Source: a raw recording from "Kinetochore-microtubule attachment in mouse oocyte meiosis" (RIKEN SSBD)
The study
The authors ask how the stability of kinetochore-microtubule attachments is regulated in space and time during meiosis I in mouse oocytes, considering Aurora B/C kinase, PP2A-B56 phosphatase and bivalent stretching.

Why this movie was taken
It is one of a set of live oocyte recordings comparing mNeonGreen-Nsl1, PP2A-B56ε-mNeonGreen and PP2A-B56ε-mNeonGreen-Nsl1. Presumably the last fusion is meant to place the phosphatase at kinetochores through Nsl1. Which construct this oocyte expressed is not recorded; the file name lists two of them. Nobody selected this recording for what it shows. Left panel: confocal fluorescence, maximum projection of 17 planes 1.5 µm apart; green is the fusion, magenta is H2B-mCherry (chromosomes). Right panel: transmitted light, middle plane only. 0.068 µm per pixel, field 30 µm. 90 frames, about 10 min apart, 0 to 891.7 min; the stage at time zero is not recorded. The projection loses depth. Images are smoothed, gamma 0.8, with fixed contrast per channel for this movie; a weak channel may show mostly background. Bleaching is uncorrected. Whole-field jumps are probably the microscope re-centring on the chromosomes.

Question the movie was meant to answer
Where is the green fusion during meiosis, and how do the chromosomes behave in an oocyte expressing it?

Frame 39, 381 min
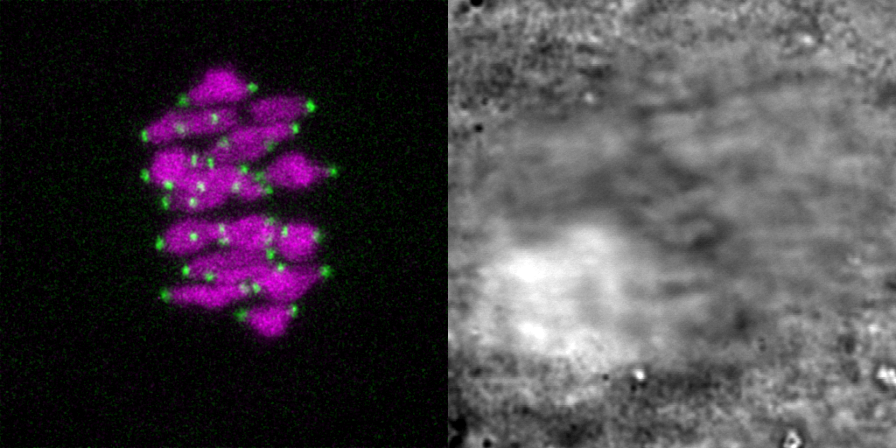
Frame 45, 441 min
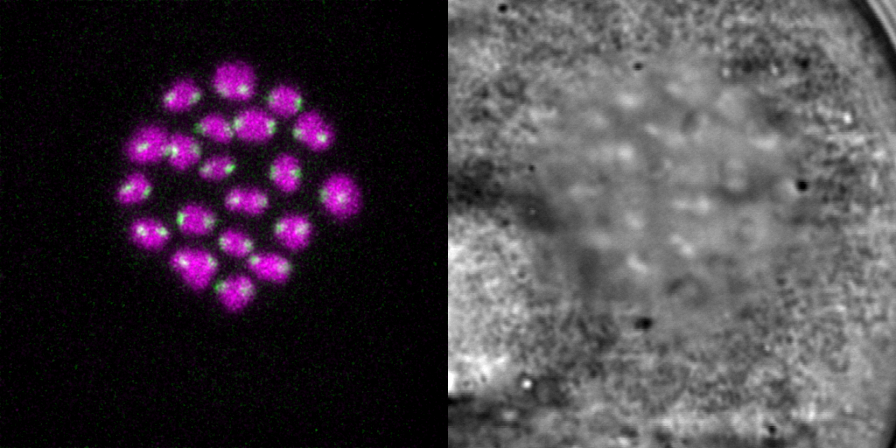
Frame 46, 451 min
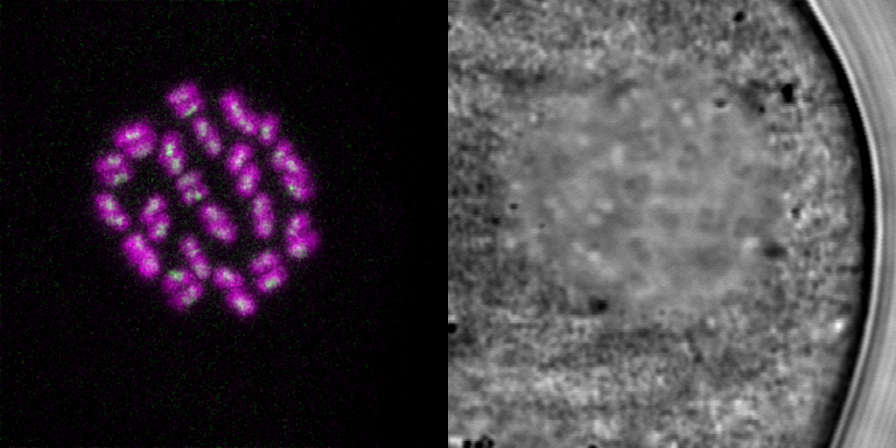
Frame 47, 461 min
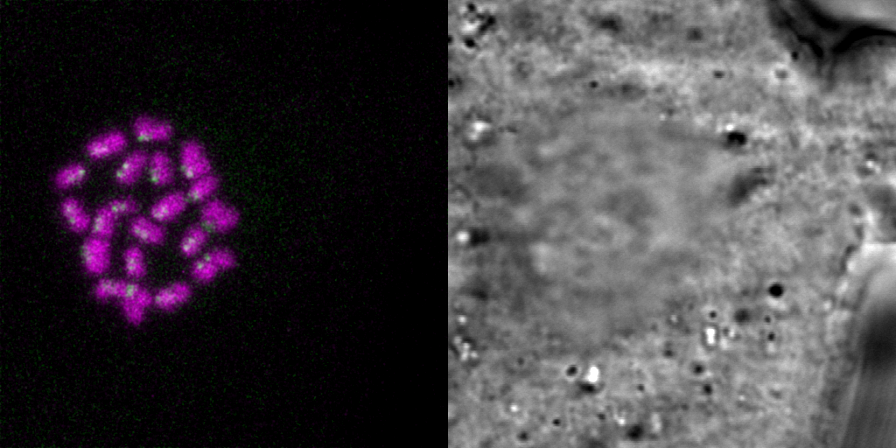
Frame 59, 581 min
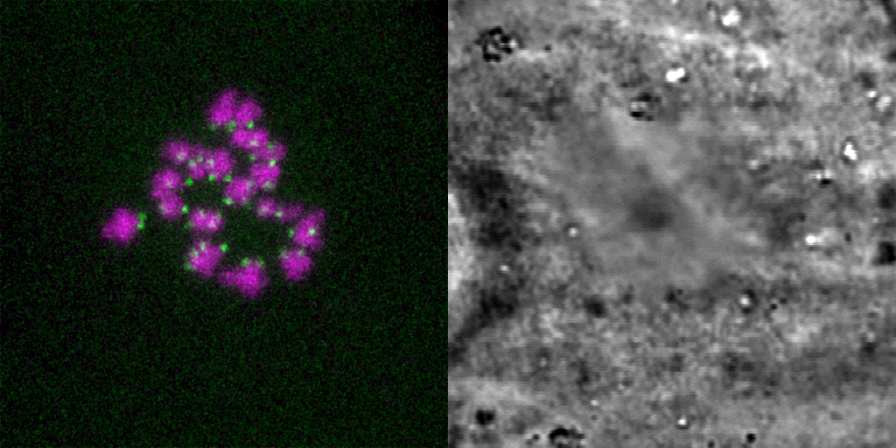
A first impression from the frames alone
Kinetochores lose most of the fusion at anaphase I and reload it while the chromosomes are still one compact mass. Seen: kinetochore fusion signal falls from 441-451 min, is lowest near 471-501 min, and rises again by 531 min, before chromosomes individualise at about 561 min. H2B-mCherry stays far steadier. Known: outer-kinetochore components are reduced in anaphase of other cells. Inference: meiosis II kinetochores may be rebuilt within about 30-60 min with no interphase, and reassembly may precede chromosome individualisation. Why oocytes would dismantle and rebuild them between divisions is not explained by the background.

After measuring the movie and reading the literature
Kinetochore signal dips between divisions in two oocytes
In two of two comparable mouse oocytes filmed through the first meiotic division, a fluorescent protein that probably marks the outer kinetochore (where chromosomes hold spindle fibres) became much dimmer after the chromosomes parted and brightened again while they were still mostly clumped; a third oocyte that never divided showed no such dip.

Two tests this claim needs, a constitutive centromere marker and raw 3D sums, could not be run. What follows rests on projections of two oocytes.

When a cell finishes mitosis it takes down the outer kinetochore and builds a new one a cell cycle later. An oocyte goes from meiosis I straight into meiosis II with condensed chromosomes and no nucleus between. Does it keep its kinetochores or renew them?

In this recording the green fusion brightens through metaphase I, then fades as homologues part. Kinetochore peaks fall from 0.52 at 431 min to 0.17 by 471 min, stay low to about 501 min, and reach 0.30 by 531 min. Faint dots persist, so the loss is partial. Chromatin of the retained set is steady. Per unit of chromatin, summed green falls from about 0.25 to 0.08 and returns to 0.26; a spot-only sum recovers to about 70% at that point (ratios). The return begins while chromosomes are one mass.

Could projection produce it? Packing undimmed spots into the compact mass predicts 0.50, more than twice the peaks seen. Sister splitting matters more: it explains most of the early peak fall. Later peaks still lie about 25% (main) and 44% (L9) below a fully split expectation, and splitting cannot explain the later doubling. 'Lose most' therefore rests on summed signal, possibly deepened by clipping.

A second oocyte (L9) repeats it with unclipped background: 0.42 to 0.10 to 0.31, the fall beginning in the frame of anaphase. There the whole-mass green sum did not fall, because diffuse green rose with chromatin density. L7 never divided and shows no comparable dip, though it has one early low of 0.19. L1 divided, fell weakly and never clearly recovered; it looks like another construct.

The cause is untested. The likeliest is the mitotic rule: Mis12-complex binding needs Aurora B and Cdk1, and Dsn1 leaves in late anaphase (PMC8595645). A brief fall of Cdk1 between divisions (established knowledge) would then give partial release and prompt return. Destruction and resynthesis of the fusion is not excluded.

The nearest paper opened, on worm spermatocytes that do not decondense, shows BUB-1 lost and regained while KNL-3 stays (PMC11651637); fly spermatocytes rebuild the KMN network in each division (PMC5957430). What is left as new is a time course for a probable Mis12-complex fusion in two mouse oocytes; none turned up in the searches, and the source paper could not be opened. A modest, largely expected result.

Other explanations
(1) Sister kinetochores splitting halve each dot. For: about twice as many dots at frame 46; explains most of the early peak fall in both oocytes. Against: later peaks go below the fully split expectation in both, spot sums fall about threefold or more, and the signal doubles again without re-fusion. Contributor; 0.12 as the main cause.
(2) Crowding, overlap or defocus. Against: fall under way at frame 47 with chromosomes resolved; frame 54 is as compact as 50 but nearly twice as bright; packing test predicts 0.50; H2B steady. 0.05.
(3) Bleaching or lamp drift. Against: recovery, H2B, L7. 0.02.
(4) Fusion destroyed at anaphase and resynthesised from injected mRNA. For: in the main movie cytoplasmic green rises with reloading. Against: L9 cytoplasm barely changes (0.036, 0.022, 0.031); L7 shows a similar slow fall and rise without anaphase. Not excluded; 0.13.
(5) The fusion is B56ε alone, released with BubR1. L1 looks like that construct; main and L9 have dots from early on. 0.07.
(6) The whole centromere signal dims (for example by antigen-independent shielding or depth affecting green only). Not testable without a centromere marker; 0.03.

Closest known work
Nearest: PMC11651637 (opened, results read): C. elegans spermatocytes, no chromatin decondensation between divisions; BUB-1 drops at anaphase I and is regained at its end, 'at least part of the outer kinetochore undergoes disassembly and re-assembly'. Same: no interphase, same order of events. Differs: male, holocentric, BUB-1 rather than Mis12 complex; KNL-3 persisted.
PMC5957430 (opened; passages and start of the S4 Fig caption read, figure not seen): Drosophila spermatocytes, EGFP-Spc105, Mis12 and Nuf2 imaged through both divisions; KMN assembly needs over 5 min after nuclear breakdown in M I and again in M II, and Spc105 is undetectable in interkinesis. Differs: male, about one hour of interkinesis with a second nuclear breakdown.
PMC8595645 (opened, passages read): HeLa, Dsn1 and Nuf2 shed in anaphase/telophase. Differs: mitosis.
PMC13336412 (opened, passages read): MIS12 on mouse oocyte kinetochores in meiosis I and II; no transition time course in those passages.
PMC5342138 (opened, passages read): Spc24 on mouse oocyte kinetochores; no dip in those passages.
PMC10156168 (opened): no relevant passage found. PMC10329006 not opened.
Left as new: the time course for a probable Mis12-complex fusion in two mouse oocytes.

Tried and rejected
Summed green over the whole chromosome mass is unusable in L9: there it RISES from 747 to 940 in frames 31-35 as H2B density rises, probably bleed-through or haze; only local-background measures were used. Taken at face value it speaks against a loss.
Peak height as a direct measure of amount was rejected after the sister-splitting simulation, which assumes complete splitting and random placement. An earlier version returned no output.
The claim that rebuilding precedes chromosome separation: about 30-50 min in the main movie, about one frame in L9.
Projection: overlap of dots was simulated and cannot give the dip in the main movie; sister splitting can give part of it; display clipping of dark green can exaggerate it in the main movie but not in L9. Averaging or excerpting played no part: every frame was measured.
L1 was not counted: weak signal, deformed cell and probably another construct. Bright green bodies at the field edge were visually outside the retained set.

